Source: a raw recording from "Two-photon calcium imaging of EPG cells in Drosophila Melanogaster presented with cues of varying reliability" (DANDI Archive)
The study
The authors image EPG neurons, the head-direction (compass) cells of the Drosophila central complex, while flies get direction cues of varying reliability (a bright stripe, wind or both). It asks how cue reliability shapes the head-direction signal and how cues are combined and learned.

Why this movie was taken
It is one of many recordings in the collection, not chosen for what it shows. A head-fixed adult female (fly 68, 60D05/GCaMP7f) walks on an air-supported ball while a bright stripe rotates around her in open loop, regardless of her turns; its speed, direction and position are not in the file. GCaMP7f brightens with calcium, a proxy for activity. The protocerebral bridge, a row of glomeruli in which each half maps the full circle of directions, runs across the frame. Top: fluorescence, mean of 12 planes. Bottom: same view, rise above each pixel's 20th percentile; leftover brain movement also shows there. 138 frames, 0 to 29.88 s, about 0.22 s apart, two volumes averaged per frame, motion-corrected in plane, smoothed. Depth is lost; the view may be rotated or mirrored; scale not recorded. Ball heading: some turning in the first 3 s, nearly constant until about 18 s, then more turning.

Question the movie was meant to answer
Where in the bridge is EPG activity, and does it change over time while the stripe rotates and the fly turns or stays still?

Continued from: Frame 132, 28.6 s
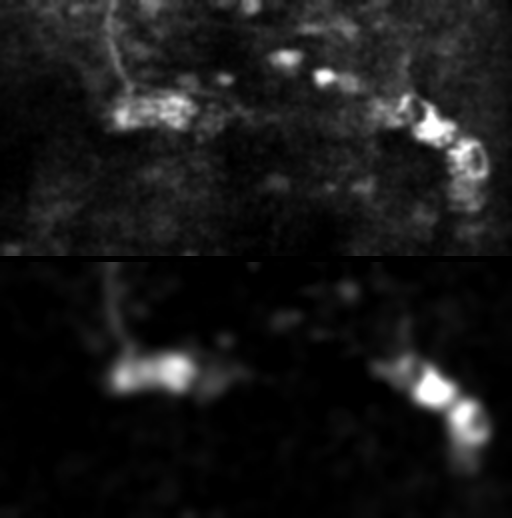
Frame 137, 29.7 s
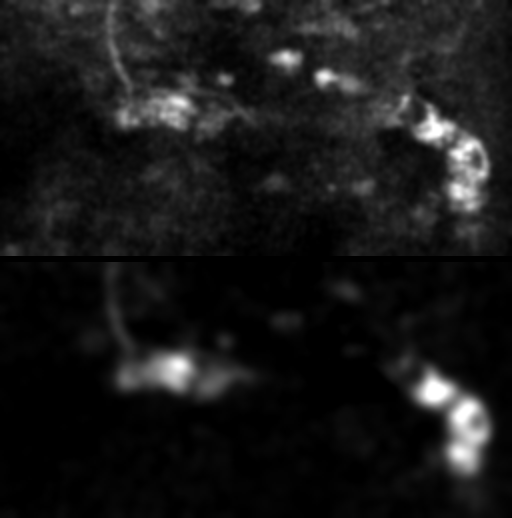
The bump keeps moving in the same direction, stretching forward faster than its trailing side withdraws. In the half where the bump began near the midline, EPG axons further down the outer arm brighten sharply at 29.0 s, dip slightly by 29.4 s and recover by 29.7 s. This copy now spans three strong glomeruli, while the weak trailing stretch toward the midline fades further. In the other half, the outer site dims gradually and the region toward the midline strengthens, though the site between them stays strongest. The represented direction has probably shifted by less than a glomerulus, as new neurons are excited before inhibition silences the older ones.

A similar outward recruitment was clear only by 15.0 s on the first lap, so this step comes about 14 s later. Other landmarks lag longer: the outer-arm glomerulus matched the former peak at 12.9 s and does so again at about 29.2 s, some 16 s apart. The bump as a whole therefore still roughly keeps its schedule, while its leading edge reaches further ahead. A stronger bump on this lap may explain that; her turning could also contribute, but it is not recorded this late.

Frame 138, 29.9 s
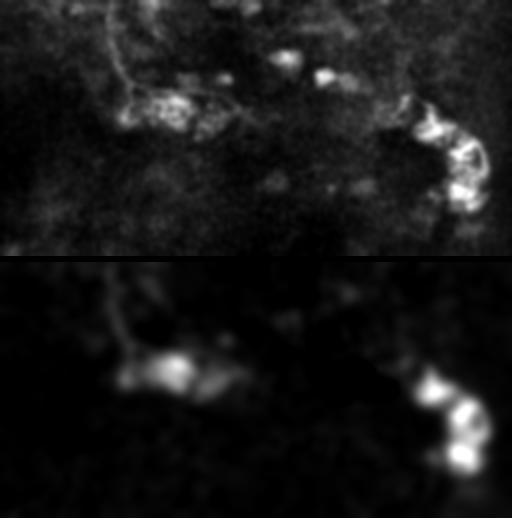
The bump leans a little further forward in its last fifth of a second, continuing the same handover. In the half with the outer arm, EPG calcium rises in the leading glomerulus, which now matches or slightly exceeds its inner neighbours, while the trailing one dims slightly. In the other half the outer edge weakens and the strongest site fades a little, with the region toward the midline roughly holding. Each change is near frame-to-frame flicker, but the rise at the leading edge extends the recovery seen at 29.7 s, so those neurons are probably being recruited in earnest.

The copies remain unequal in brightness and broad, so trailing neurons have not yet been silenced. The movie ends with the bump well into its second lap, having travelled mostly one way while she held still, turned one way, and turned back. That favours the rotating stripe as the main driver. Of the two brief reversals, only the first coincides with a recorded turn back, so only that one can reasonably be put down to self-motion. Without the stripe's position, stripe following stays an inference.

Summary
EPG neurons form a compass in which recurrent excitation and broad inhibition are known to sustain one bump of activity, copied in each bridge half. PEN neurons shift it with turning, and visual ring neurons tie it to landmarks. At 0 s EPG calcium sits at one outer end and near the midline. Both copies then step along the bridge in matched directions, with leading glomeruli recruited as trailing ones fall quiet. After a brief reversal at about 2.4 s, as the ball turns back by about 30°, the bump advances through 8.3 s to the opposite outer arm by 15.0 s. It dims at 15.5 to 15.7 s, wraps around and reforms near its starting place by 17.0 s, a full circuit at roughly 21° per second. A second lap follows, with holds, a second reversal at 23.6 to 23.8 s and a rebound. The bump passes its 8.3 s position again at 25.7 s and occupies the outer arm at 29.9 s. The stripe probably drives most of this, since the bump circles at much the same pace whether she holds still or turns.

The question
The movie answers where and whether clearly, but why only partly. EPG activity occupies a limited, moving stretch in each bridge half, usually one to three glomeruli, and it changes continually. The outer-end and midline pattern at 0.0 s returns at 17.0 s, the 8.3 s pattern returns at 25.7 s, and by 29.9 s activity has reached the outer arm again. Travel from about 4 to 17 s, with ball heading constant to within a few degrees, shows that the bump moves without self-turning. Between 19 and 25 s she turns by about 109°, then back by about 19° by 27 s, when the record ends; the bump keeps its direction and stays roughly 17 s behind its first lap. Two other stripe recordings from this fly also show steady circling, one about every 3.8 s in the same direction and one about every 11.6 s in the opposite direction, far from what her ball turning would give. Together these favour stripe following over drift or PEN-driven rotation, but without the stripe's position it stays an inference.

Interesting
1. Only one of the two clear reversals matches recorded turning. At about 2.4 s the ball turns back as the bump steps back; near 23.6 s it keeps turning the same way at one-second sampling. Self-motion may briefly override the visual pull, as in another recording from this fly, where a turn of about 145° goes with a two-second reversal, but the second event may be wobble of a loosely held bump. I am moderately sure of the first and unsure of the second. Aligning bump velocity with finely sampled ball yaw and stripe position, then silencing PEN neurons, would test this.

2. At matched positions the bump is about 1.2 to 1.6 times brighter around turning than when she is still (0.4 against 17.4 s, 22.7 against 5.0 s, 26.2 against 9.4 s). This fits other work in which bump amplitude rises with rotational speed (PMC9729112, PMC5440168). Position matters too: within the still period the bridge signal nearly doubles from 4 to 12 s, and the glomeruli next to the midline are dim in all three recordings of this fly, so part of the dip at 15.7 s may be uneven GCaMP or focus. Confidence is moderate, with few comparisons and forward walking unknown. A calcium-insensitive reference label and many moving and still bouts would separate these.

3. The lag between laps is about 17 s near 8.3 and 25.7 s and still about 16 s when the outer arm matches the former peak (12.9 and 29.2 s), but about 14 s for first recruitment of the far arm (15.0 and 29.0 s). The leading edge of a stronger bump may reach further ahead, or her turning may change its lead. The timing difference is fairly clear, its cause uncertain. Stripe-locked tracking, with and without self-turning, would test this.

